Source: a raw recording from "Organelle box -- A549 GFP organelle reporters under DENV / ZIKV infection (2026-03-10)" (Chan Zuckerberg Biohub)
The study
Live human A549 lung adenocarcinoma cells, each well carrying one GFP-tagged organelle marker, were imaged in 3D every 6 h on a spinning-disk confocal: two uninfected wells, one given Dengue virus and one given Zika virus. The collection allows organelle appearance and cell behaviour to be compared across these conditions.

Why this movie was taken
It is one field from uninfected control well B4, one of 31 control fields with this marker, and was not chosen for any event. Left panel: GFP-tagged SLC3A2, a plasma membrane marker, as a maximum projection that may not span the full cell depth (gamma 0.7; brightest parts can saturate). Right panel: label-free phase of the same field, one plane. Both are grey, 0.353 µm per pixel, about 211 µm across each panel. There are only 4 frames, at 0, 6, 12 and 18 h after the first frame; cells can move, divide or detach unseen between them. Contrast is fixed across this marker's movies; bleaching, drift and focus are uncorrected. Virtual-stain channels are not shown. Fields of one well may overlap and are not independent replicates.

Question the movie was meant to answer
Without virus, what do the SLC3A2 signal and the cells' shape, number and arrangement look like over 18 h, as a baseline for the infected wells?

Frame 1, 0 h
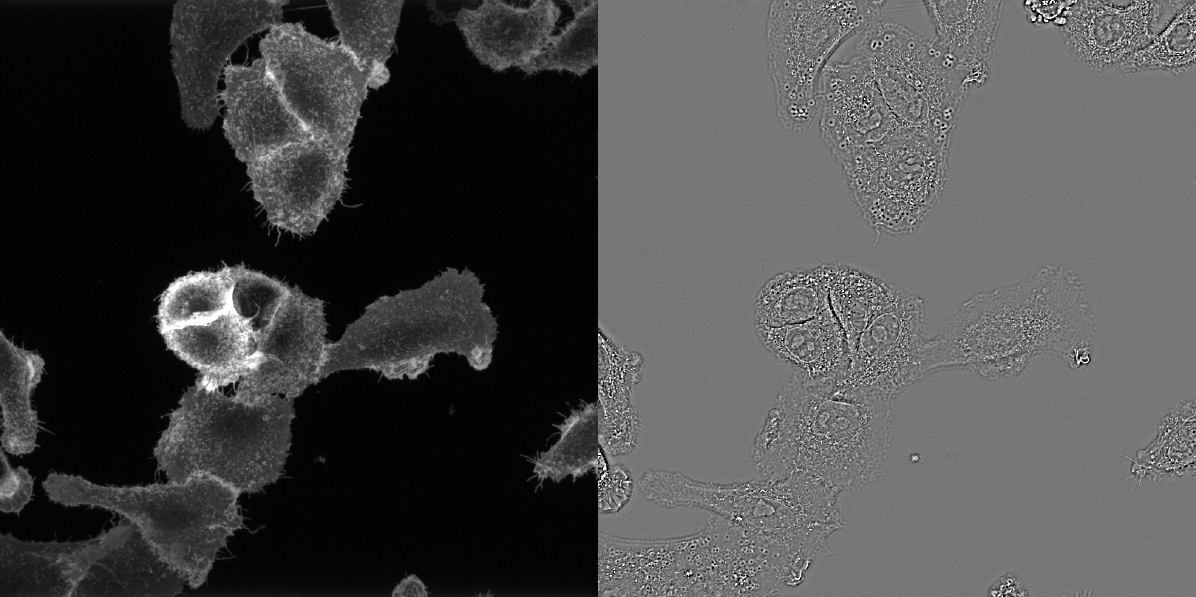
These A549 cells are lung adenocarcinoma epithelial cells that adhere to the substrate, migrate, divide and form loose islands. SLC3A2 (CD98hc) is known to partner with light chains such as LAT1 to hold amino acid transporters at the plasma membrane, and to bind β integrins, linking nutrient uptake to adhesion (PMC10562705). Its GFP tag therefore outlines the cell surface. This uninfected well will show how much the surface, shape and cell number change over 18 h without virus.

The culture is now sparse, with small islands over about a third of the substrate, and most cells look healthy in phase, with intact interphase nuclei, nucleoli and granular cytoplasm. One exception at the upper edge is a rounded body ringed by vesicles and almost without SLC3A2 signal, probably a dying or dead cell. SLC3A2 decorates short surface ridges or microvilli and thin edge protrusions, probably filopodia or retraction fibres. It is strongest at cell–cell contacts, where two membranes stand side by side and are seen nearly edge-on, so brightness there need not mean recruitment. The compact central cluster is brightest, perhaps because its cells are taller or express more protein; its one dark-topped member may have an upper surface outside the projected depth. Beside it, an elongated cell keeps a narrow tail on the island and spreads a broad outer edge, a shape typical of migration, though one frame cannot show movement.

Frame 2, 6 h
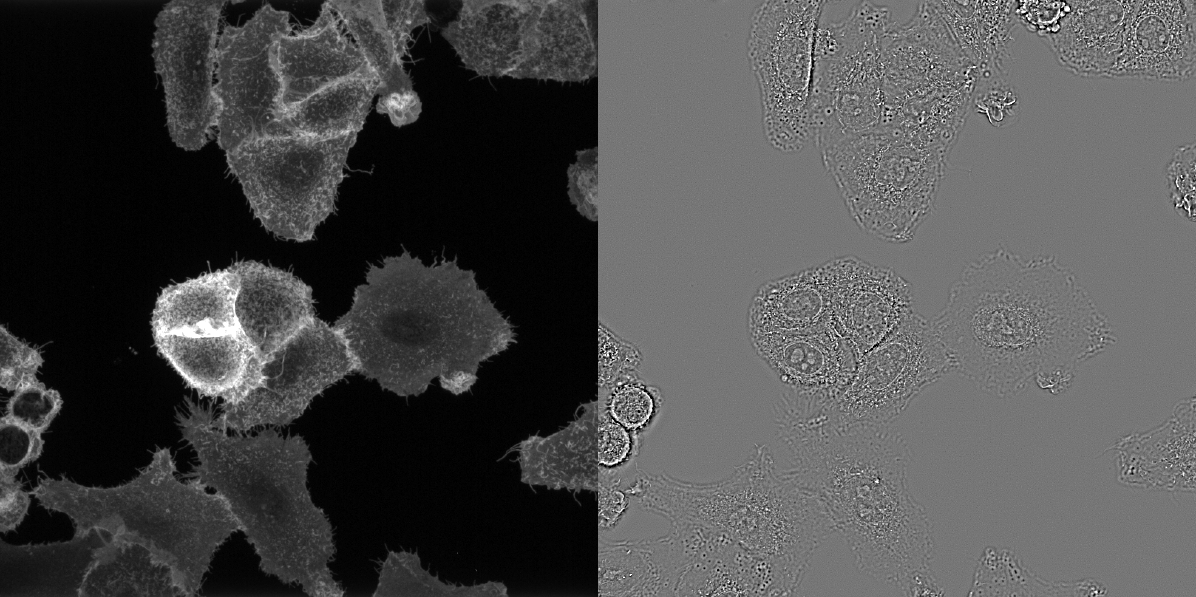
Over these six hours most cells remodel their shape and contacts in place, while at least one moves away from its island. The elongated cell beside the central cluster has lost its tail and spread into a broad, flat disc that still touches its neighbour, while its nucleus has hardly shifted, which weakens the earlier migration reading. Actin-driven spreading in all directions probably replaced its polarised shape. Its SLC3A2 signal stays dim, with only sparse surface ridges, as expected of thin, smooth membrane. The cell below the cluster, by contrast, has elongated away from it and, if it is the same cell, has carried its nucleus nearly 40 µm, about a cell's length; thin fibres on the side it left are probably retraction fibres left as adhesions released. Such spreading and movement raise the covered substrate from about 34% to 44%.

The cluster's dark-topped cell now shows a ridged surface, supporting the idea that its top previously lay outside the projection. The bright pair's contact is wider and more irregular, perhaps from folded or tilted membrane. In the upper island, boundaries have rearranged and an extra one appears, through division or a cell moving in. At the left edge, two rounded cells lie side by side, possibly recent daughters, but no division was captured.

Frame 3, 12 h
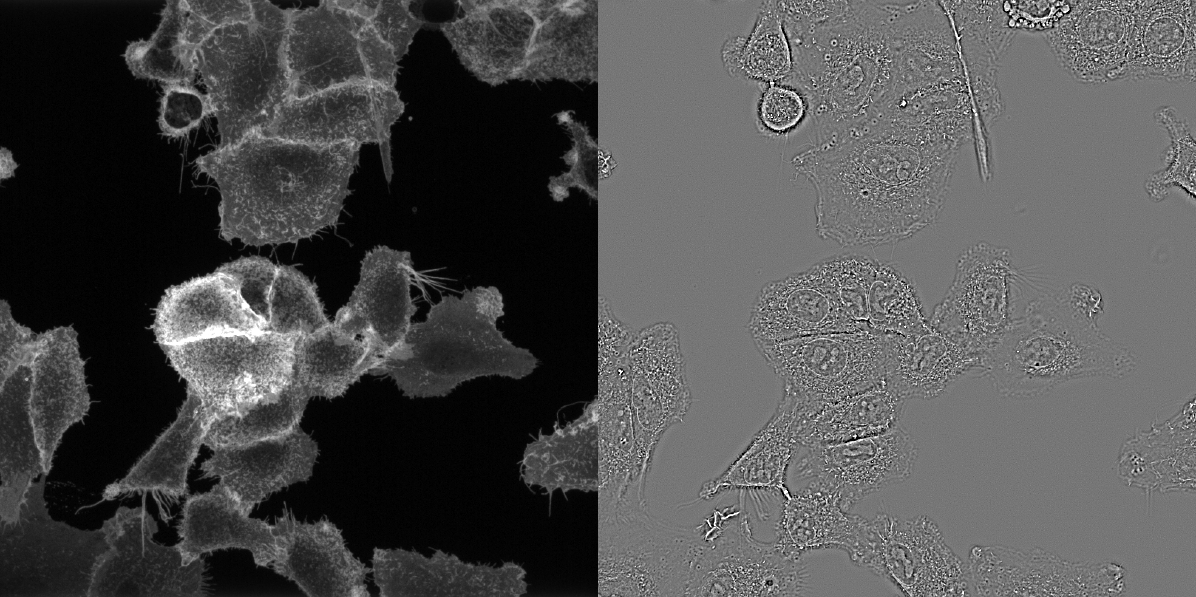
Proliferation and rearrangement now build up the islands. In the central cluster, the dark-topped cell has been replaced by two smaller cells with a new SLC3A2-lined boundary between them and separate nuclei in phase. Division is the most likely explanation, with the daughters staying adherent, although mitosis itself was missed. The rounded pair at the left edge is gone and two spread cells share a border there, which fits the earlier guess of daughters re-flattening. Beside the upper island, a newly rounded cell ringed by SLC3A2 is joined by a thin, phase-bright neck to a thick, partly rounded cell. They are probably daughters late in division, the neck being an intercellular bridge, though a chance contact or a detaching cell cannot be excluded.

The lower bright cell has spread, and its ragged edge seems to overlap neighbours; the bright pair's contact is narrower and straighter, so its earlier width was probably transient folding. The flat disc has probably become the smaller dim cell farther out. Several neighbours bear long fibres, and a scatter of SLC3A2 puncta lies on bare substrate near the triangular cell, where a cell lay six hours earlier, so they are probably membrane left by retraction. Neighbours have moved or divided too much for secure tracking across six hours.

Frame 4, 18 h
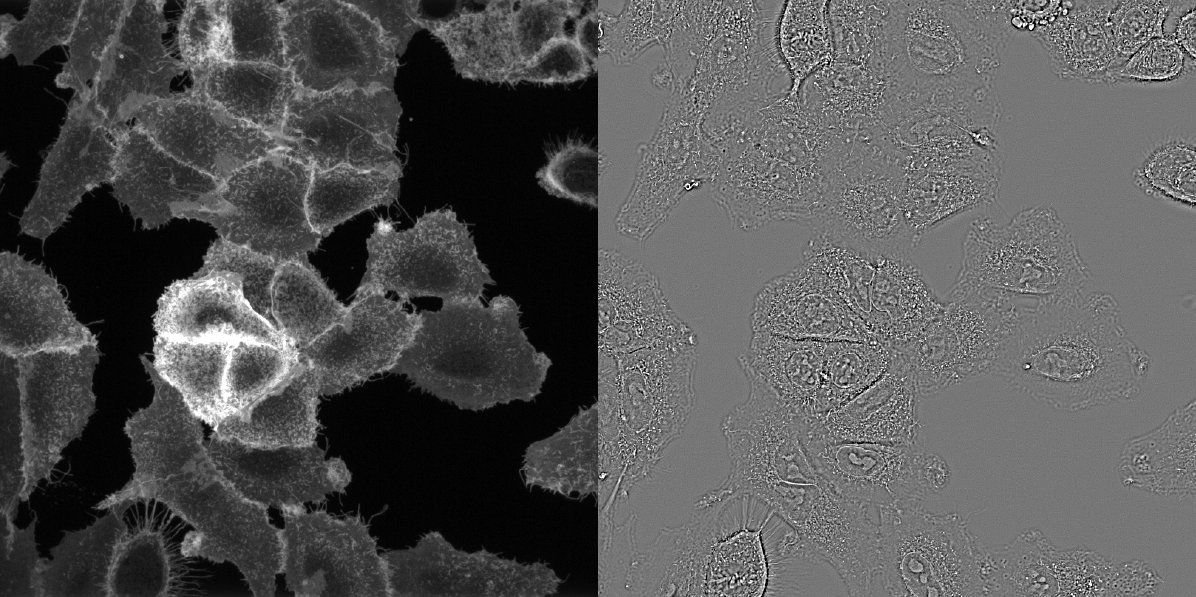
Division and spreading continue to fill the bare substrate, raising coverage from about 50% to 67% and joining the upper island to the central cluster. The lower bright cell is now two smaller cells, each with its own nucleus and a new SLC3A2-lined boundary between them, so it very probably divided and its daughters stayed attached. Both remain at least twice as bright as most neighbours, which favours higher tagged-protein expression passed on at division, though compact, tall shape may still contribute.

Two cells now appear caught in mitosis. One near the bottom has contracted to a thick body ringed by radial retraction fibres, and one in the upper island is thick and bright in SLC3A2, with short fibres. In each, phase shows short rods gathered in a band across the cell and no clear nuclear outline, as expected of chromosomes near metaphase. In other cells, entry into mitosis dismantles focal adhesions, allowing rounding and the formation of retraction fibres (PMC9106588).

In the upper island, cells have advanced into the gap and formed several new boundaries. Smooth brighter patches along some borders are probably overlapping lamellae, which stack extra membrane in the projection. The earlier rounded cell is no longer recognisable, so its outcome stays open.

The uninfected baseline is therefore increasing crowding and changing shapes, with SLC3A2 still marking surface ridges and contacts and no widespread cell loss.

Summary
SLC3A2 is known to carry amino acid transporters to the cell surface and to bind β integrins, so its GFP tag shows how A549 cells deploy their plasma membrane as they adhere, spread and divide. At 0 h, small islands sit apart on bare substrate, with SLC3A2 on surface ridges, edge protrusions and cell–cell contacts. By 6 h, an elongated cell has flattened into a disc, a cell below the cluster has moved away, and upper-island boundaries have rearranged. By 12 h, two cells replace the dark-topped cluster member, and spread cells replace the rounded pair at the left edge; both changes are best explained by division followed by re-spreading. A rounded cell joined by a thin neck to a thick neighbour is probably a late-dividing pair. By 18 h, the lower bright cell is two nucleated cells with a new boundary, advancing cells link the upper and central islands, and two thick cells hold chromosome-like bands, probably near metaphase. Daughters seem to stay attached, so islands grow from within, while spreading and cell entry extend them. Contacts form and reshape throughout, yet the marker stays at the surface. Six-hour gaps hide most of each division and make many identities uncertain.

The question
Partly answered. All four frames show SLC3A2 along the surface and contacts, with no obvious lasting shift to internal structures, although projection limits that judgement. Expression or membrane density differs strongly between cells, but the typical signal in covered areas hardly changes. Shapes vary among compact, spread, elongated and rounded forms. Comparing 0 with 18 h, cell number rises by eye from about 20 to the mid-30s, including edge cells, through probable divisions and possible entry; the covered area roughly doubles, from 34% to 67%. Two other control fields also filled in, from 44% to 64% and from 56% to 89%. No widespread loss appears, though one vesicle-ringed, nearly unlabelled body at the upper edge, probably a dying or dead cell, is there throughout, so an occasional such body belongs to the baseline. Infected wells should therefore be judged against growing, crowding cells. These few fields cannot give the variation between wells, division or death rates, or a reliable intensity trend, and no infected well is shown here.

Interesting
First, the bright pair keeps its shared contact at every time point while neighbours rearrange, and the probable daughters at 18 h remain bright. Inherited high expression is likely: the lower cell dims only by about a tenth as it spreads at 12 h, staying more than twice as bright as its neighbours, so compact, tall shape probably adds little. Whole-cell 3D intensity, normalised to a second membrane dye and followed by lineage, would separate these.

Second, fibres and puncta lie beside retracting cells at 12 h. They could be membrane left on the substrate, possibly migrasomes, which are known to form on retraction fibres and stay behind when these break (PMC5674152). I am fairly confident of retraction fibres but not of migrasomes; minute-scale imaging with a tetraspanin-4 or integrin marker would test this.

Third, a lumpy, SLC3A2-bright body sits at the edge of the elongated cell at 0 h, the disc at 6 h and the outer dim cell at 12 h; a flatter bright bump is there at 18 h. Similar bodies sit at cell edges and tips in other control fields, which favours a part of the cell's own surface, such as a ruffle or folded membrane, over a fragment of a dead cell. Its persistence and identity remain uncertain; frequent 3D imaging with actin and membrane-integrity dyes would distinguish these.

